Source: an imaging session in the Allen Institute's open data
# Fast gratings turn down parvalbumin interneurons in a resting mouse's visual cortex, and a fidget pulls them in opposite directions

Parvalbumin (PV) interneurons are often pictured as a brake that presses harder as sensory input grows. In this patch of mouse primary visual cortex, strong input often eased the brake instead. A high-contrast grating drifting quickly lowered the activity of 57 of 66 PV cells. Soon after the mouse had moved, cells in the upper layers responded better to faint stripes than to bold ones, and one and the same grating excited them or failed to, depending on what else had recently been on the screen.

The animal's own state moved these cells further than the average grating did. A brief shuffle on the wheel sent some PV cells up and their neighbours down, for as long as twenty seconds. A group of eight cells was most active in two seemingly opposite conditions: running, and occasional surges during prolonged stillness.

## The cells and the experiment

Most cortical PV cells are fast-spiking basket cells, which inhibit the cell bodies of nearby pyramidal neurons. A minority are chandelier cells, which target the start of the axon. Basket cells collect excitation from many local pyramidal cells, so their activity partly reports what the surrounding network is doing. They are inhibited by one another and by somatostatin (SST) interneurons. A PV cell can therefore fall quiet because its excitatory neighbours have, or because other interneurons are holding it down.

The recording comes from one four-month-old male mouse whose PV cells made the calcium indicator GCaMP6s. A two-photon microscope followed eight planes of a column 400 µm wide, about 9.5 times a second for an hour. The top plane, in layer 1, held fibres but no usable cell bodies. The others gave 66 distinct cells, probably missing the quietest. Here "upper" means the 16 cells at 97–189 µm, in layer 2/3, and "deep" means the 35 at 340–402 µm, probably in and around layer 4. Another 15 lay between.

The mouse had no task. It saw 1,092 gratings drifting in eight directions, each for two seconds, with one second of grey between. In contrast blocks, the gratings drifted at 1 Hz and ranged from 5% to 80% contrast. In drift-rate blocks, contrast stayed at 80% and the rate ranged from 1 to 15 Hz. The two kinds of block alternated, twice each, with six minutes of grey at half-time. The mouse ran for only 78 seconds in all, so this is chiefly a portrait of cortex at rest. No record of its eyes or eyelids was available.

Changes are given as a percentage of each cell's usual fluorescence. A response compares the last second of a grating with the moment before it began, and ± marks the standard error across trials. The indicator cannot resolve single spikes in these cells, so the signal is best read as a smoothed firing rate.

## Fast motion pushes PV cells below their resting level

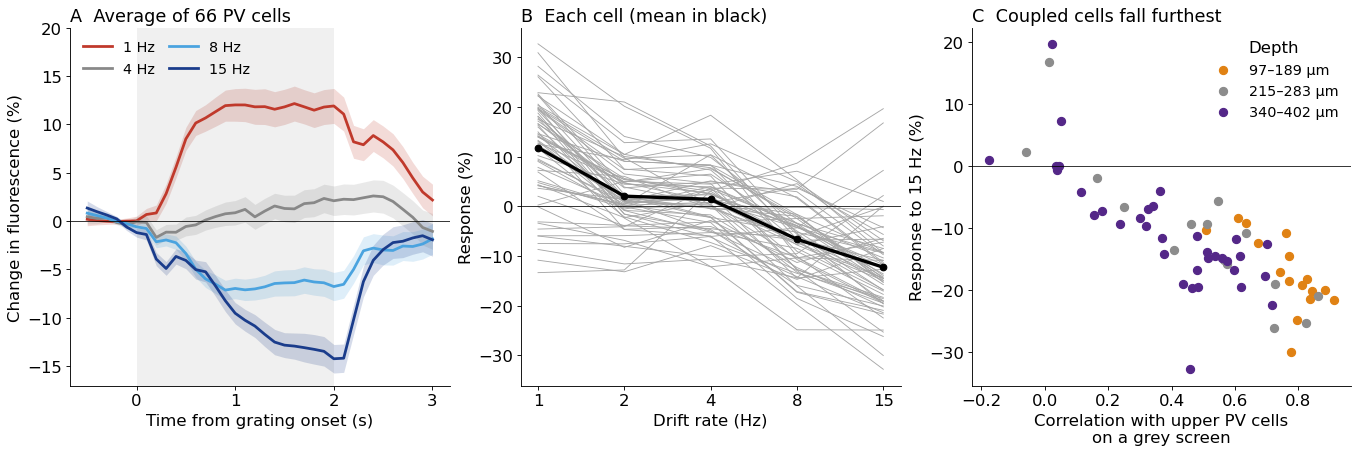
Drift rate set the sign of the response. At 1 Hz, or 25 degrees per second, the population rose by 11.8 ± 1.7%, and 53 cells were reliably excited. At 2 and 4 Hz the average barely moved. At 8 Hz it fell by 6.6 ± 1.2%. At 15 Hz it fell by 12.2 ± 1.3%, with 57 cells suppressed and only three excited. Upper cells fell by 17% and deep cells by 11%.

The fall was not simply the fading of the previous response. Fifteen blank trials in the same blocks produced no average change (0.4 ± 4.3%), and the cells recovered as soon as the fast grating disappeared. They took 0.8 seconds to sink halfway, but only 0.3 seconds to climb halfway back. Some of that asymmetry belongs to the indicator, which brightens faster than it dims. Suppression appeared in both drift-rate blocks, on trials with a motionless mouse, and with or without correction for light from surrounding fibres.

Excitation by slow gratings reached half its height in about 0.4 seconds at every depth. Any sequence from layer to layer was too quick to see.

Mouse visual cortex is known to favour slower rates than its thalamic input does (Camillo et al., 2020, Frontiers in Neuroscience, in anaesthetised mice). That preference would explain a weak response to 15 Hz, but a negative response needs something more. These PV cells must be substantially active in front of a blank screen, and fast motion must either remove the drive behind that activity or add inhibition.

## The cells that follow the crowd are the ones that fall

With the screen grey and the mouse still, the upper cells rose and fell together. Their fluctuations over a few seconds or less had a median correlation of 0.63, even for pairs in different planes and more than 100 µm apart sideways. Their average wandered from 37% below its usual level to 55% above it, a range several times the mean response to any drift rate. Deep cells were less alike, with a median correlation of 0.18, though they were also dimmer and noisier.

Shared activity dominated during stimulation too. In held-out stretches of the recording, the gratings predicted 8% of the variance of a typical cell. Recent wheel movement predicted 14%. The simultaneous activity of PV cells in other planes, which includes both of those influences, predicted 72%.

How closely a cell followed the upper cells on the grey screen foretold how far it fell at 15 Hz (panel C above). The rank correlation was −0.79, and it was just as strong with the upper cells themselves left out. Cells that ignored the shared fluctuation were spared or even excited. Coupling worked both ways, since the closest followers also rose most at 1 Hz (0.64).

The simplest reading is that the shared fluctuation is the ongoing activity of the local pyramidal network, pooled by PV cells, and that fast gratings damp this network. If so, less PV activity need not mean that pyramidal cells are released, because excitation and inhibition may be falling together. Pyramidal cells were not recorded, so this remains an inference.

## Upper cells favour faint gratings after the mouse has moved

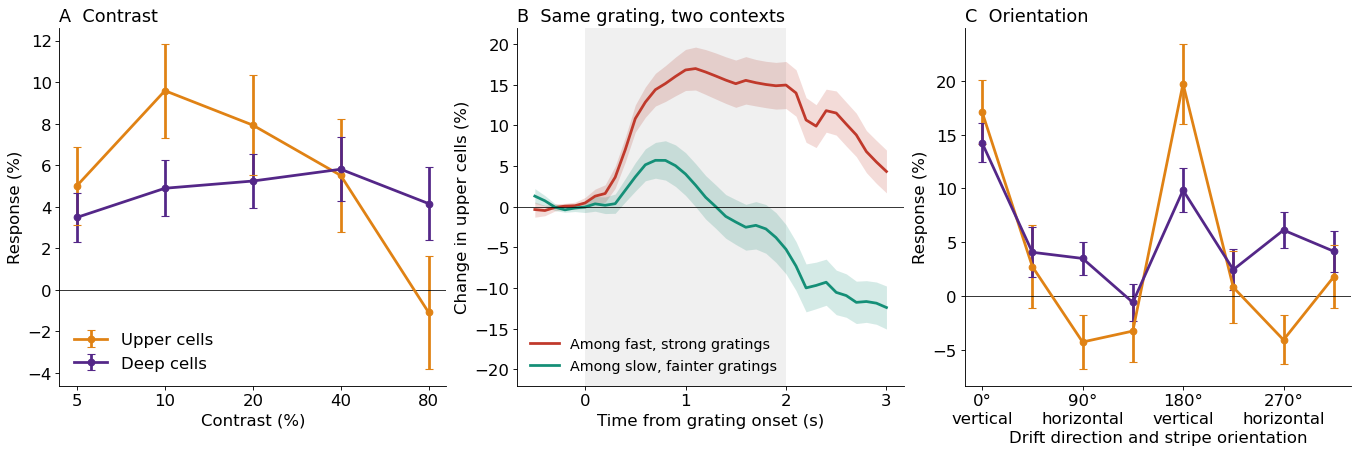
In the contrast blocks, upper cells rose by 8.7 ± 1.6% for gratings of 10–20% contrast, but changed by −1.1 ± 2.7% at 80%. The bold grating did reach them. They rose by about 5% in its first second, then slid downwards, and were 11.5% below their starting level shortly after it ended. Faint gratings left them at about the level seen on the few blank trials, so the preference may owe more to suppression by high contrast than to excitation by low contrast.

The preference belonged to the 20 seconds after a movement, when faint gratings gave +13 ± 3% and bold ones −12 ± 3%. After longer stillness they gave +2 ± 3% and +5 ± 5%, and while the wheel was moving both gave about +13%.

Over all trials, 18 of the 31 cells above 300 µm reliably favoured low contrast and one favoured high. The deep cells were divided, with 12 favouring low and 11 high, which made their average curve almost flat. These preferences repeated across the two contrast blocks (correlation 0.87). The gradient with depth was imperfect, since the four shallowest cells showed little preference on average.

This pattern fits what is known of the neighbours. With the same kind of gratings, Millman and colleagues (2020, eLife) found that layer 2/3 pyramidal cells respond more to low contrast than to high, that deeper pyramidal cells do not, and that SST cells, imaged in layer 4, respond only at high contrast. Upper PV cells may inherit the preference of the pyramidal cells around them. The early rise and later fall would follow if incoming excitation were overtaken by SST inhibition.

## The same grating has two different effects

One stimulus, 80% contrast at 1 Hz, occurred in both kinds of block. Among the slow and mostly fainter gratings of the contrast blocks, it left upper cells with no net response. Among the bold and mostly faster gratings of the drift-rate blocks, it raised them by 15.7 ± 2.7% and held them there (panel B above). Across the four blocks in order, the response was −2%, +14%, 0% and +17%. Slow drift of the preparation cannot produce such an alternation. In all, 34 of the 66 cells responded reliably more in the drift-rate blocks, and none responded reliably less.

Behaviour alternated too: the mouse moved for 19% of the time in contrast blocks and 8% in drift-rate blocks. The difference in response survived allowance for movement, orientation and starting level, but it depended on state. With those allowances, it was 32 ± 6 percentage points within 20 seconds of a movement, and only 8 ± 4 after longer stillness. The context effect belongs mainly to a recently active mouse.

History also acted over seconds, and in an unexpected direction. In drift-rate blocks, a grating with the same orientation as its predecessor drew a population response 5.8 ± 1.3 points more positive than a changed one. Ordinary fatigue of excitation predicts the reverse. Contrast blocks showed no such effect, even after their bolder gratings, so it is not a general rule.

A plausible explanation is that the suppression is what adapts. Heintz and colleagues (2022, Nature Communications) found that during sustained high contrast most SST cells weaken, while PV cells grow more active over several seconds. A steady diet of bold gratings could tire the suppressive pathway and uncover excitation. Adaptation in the retina or thalamus could also contribute.

Over the hour, responses did not wear out: the fall at 15 Hz was 10.5% in the first drift-rate block and 14.1% in the second. When the session's first fast gratings arrived, the mouse stirred and upper cells dropped to half their usual fluorescence for 40 seconds, their lowest stretch of the hour. Shorter dips of 41–52% accompanied five other bouts of movement, so this need not be a response to novelty.

## The column leans towards vertical stripes

PV cells are usually described as broadly tuned, yet this population had a marked common bias (panel C above). For gratings of at least 40% contrast and no more than 4 Hz, vertical stripes raised it by 12.9 ± 1.6%. Horizontal and oblique stripes raised it by 3% or less. Both directions of sideways drift worked. With fainter gratings the bias was broader, and one oblique matched vertical at about 9%. The upper cells' null response to the bold grating in contrast blocks was a balance, with vertical stripes giving +19% and horizontal stripes −9%.

Forty-one cells preferred vertical, 16 horizontal and nine an oblique. Sixty kept the same preference in both halves of the session. The mesh of PV fibres around the cells preferred vertical at 63 of the 66 sites, yet about a dozen cells held to horizontal in both halves. Their tuning cannot be explained as light borrowed from that mesh.

PV cells are known to connect most strongly with pyramidal cells that share their selectivity (Znamenskiy et al., 2024, Neuron). The majority here may sample a local excess of vertical-preferring input, and the minority a different set of partners. One column cannot show whether the bias reflects this location, this mouse, or how the screen appeared from that part of the visual field.

## A fidget divides the population by depth

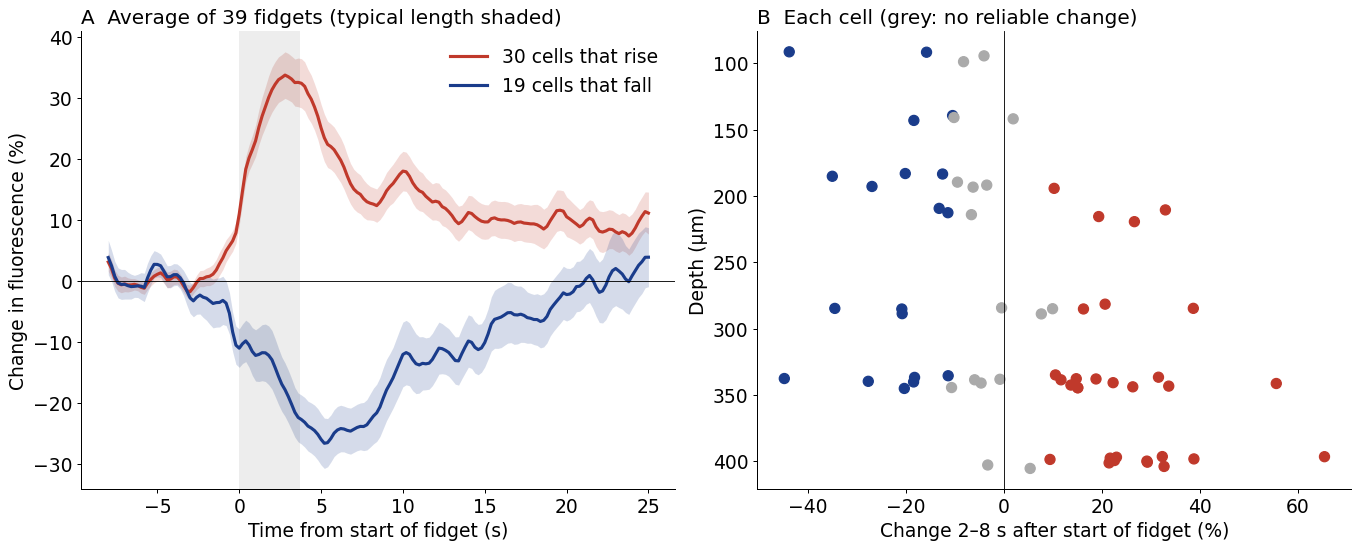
On 39 occasions the mouse broke at least 15 seconds of stillness with a small movement, typically lasting 3.7 seconds and rocking the wheel through about four centimetres for a net advance of one. Thirty cells rose reliably, by 25% on average, and 19 fell, by 22%, with the other 17 filling the range between. The rising cells peaked at about three seconds, while the wheel was typically still moving, and their long tail partly reflects further movements. The falling cells reached their trough at about five seconds and needed some twenty seconds to recover.

Depth predicted the sign. Of the 16 upper cells, eight fell and one rose. At 402 µm, 11 of 13 rose and none fell. The two kinds mingled in between, and one opposed pair lay only 15 µm apart. Each cell's reaction was highly repeatable between halves of the session (correlation 0.95), and the same pattern accompanied movement on the grey screen (0.81).

Movement can shift cells in and out of focus and mimic such a split. Eight cells seemed, from position and similar activity, to appear in two planes. As focus drifted over the hour, one image of each brightened while the other dimmed, yet after fidgets both changed in the same direction in seven cases. The fibre mesh, which is less sensitive to focus, also fell by 13–17% in the upper planes and barely changed in the deep ones. Within a plane, fidget responses did correlate with slow changes in brightness (0.4–0.5), so focus may affect their size. It is unlikely to have created the split.

Dipoppa and colleagues (2018, Neuron) described a similar depth dependence within layer 2/3 during running. Here a brief shuffle was enough, and its effect far outlasted it. That suggests a change in arousal, perhaps carried by acetylcholine or noradrenaline, which would shift PV activity from upper to deeper cells. Fidgets were not simply small runs, however. During the little real running available, only six of the 19 falling cells were below their resting level.

## Eight cells surge during running and now and then in long stillness

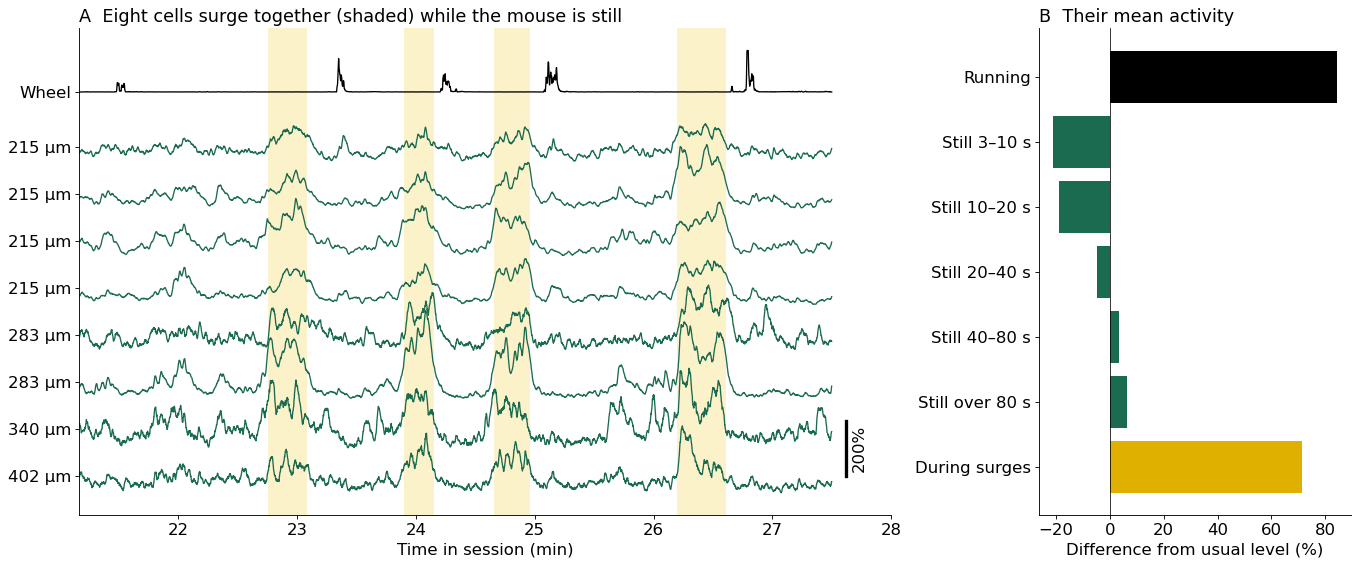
No cell was wholly blind to the gratings, but some had little to do with them. Eight such cells, spread over four planes from 215 to 402 µm, stood out for their slow, shared activity. Gratings predicted a median 3% of their variance, against 10% for the rest. During stillness they correlated with one another at about 0.7, and with other PV cells at about 0.2. They included all three cells excited by 15 Hz, although only one of those stayed clearly excited in both blocks without background correction.

During running, these eight cells averaged 84% above their usual level, compared with 21% for the others, though three rose only modestly. For the first twenty seconds after a movement they lay about 20% below it. Then, with the wheel motionless, they sometimes surged together. Fifteen surges passed 40% above the usual level, lasting 4 to 33 seconds and averaging 71%. None began within 20 seconds of a movement. The median wait was 69 seconds, against 31 seconds for randomly chosen still moments. Surges filled only about a tenth of long stillness, which otherwise left the cells near their usual level. Most came in the quieter drift-rate blocks, but one occurred on the grey screen.

The group was picked out by its activity, which flatters these numbers. Still, when surges were identified from four members in one plane, the four members in other planes rose by 90%, against 16% for a typical remaining cell. The surges were not theirs alone. Eight other cells, six of them upper, rose by about 60% in surges but by only 5% in running. What marks the group is the combination.

The surges may mark the mouse becoming drowsy, though the evidence from sleep is mixed. PV activity climbs over the course of a slow-wave sleep episode (Niethard et al., 2021, Journal of Neuroscience), but is lower overall than in waking (Niethard et al., 2016, Current Biology). Molecular identity may also matter: putative basket cells are most active in quiet, synchronised states and putative chandelier cells during running (Bugeon et al., 2022, Nature). This group fits neither description neatly. Without pupil measurements, brain waves or molecular labels, both the state and the cell type are guesses. Unseen movements of the face or body also remain possible.

## What this column suggests

In this one mouse, PV activity did not measure stimulus strength. It started from a high, restless resting level, which slow vertical stripes raised and fast motion lowered. Upper cells behaved largely as a single pool, sensitive to contrast and to recent history mainly in the wake of a movement. Deeper cells were more varied and were more often recruited by movement. An average over all PV cells would hide much of this, as would treating every stationary moment as one state: the same cells behaved very differently ten seconds and a minute after the mouse last moved.

The main open question is what the pyramidal cells do when a fast grating turns PV cells down. If they fall too, the whole local network is being quieted. If they rise, fast motion may be lifting inhibition from their cell bodies.

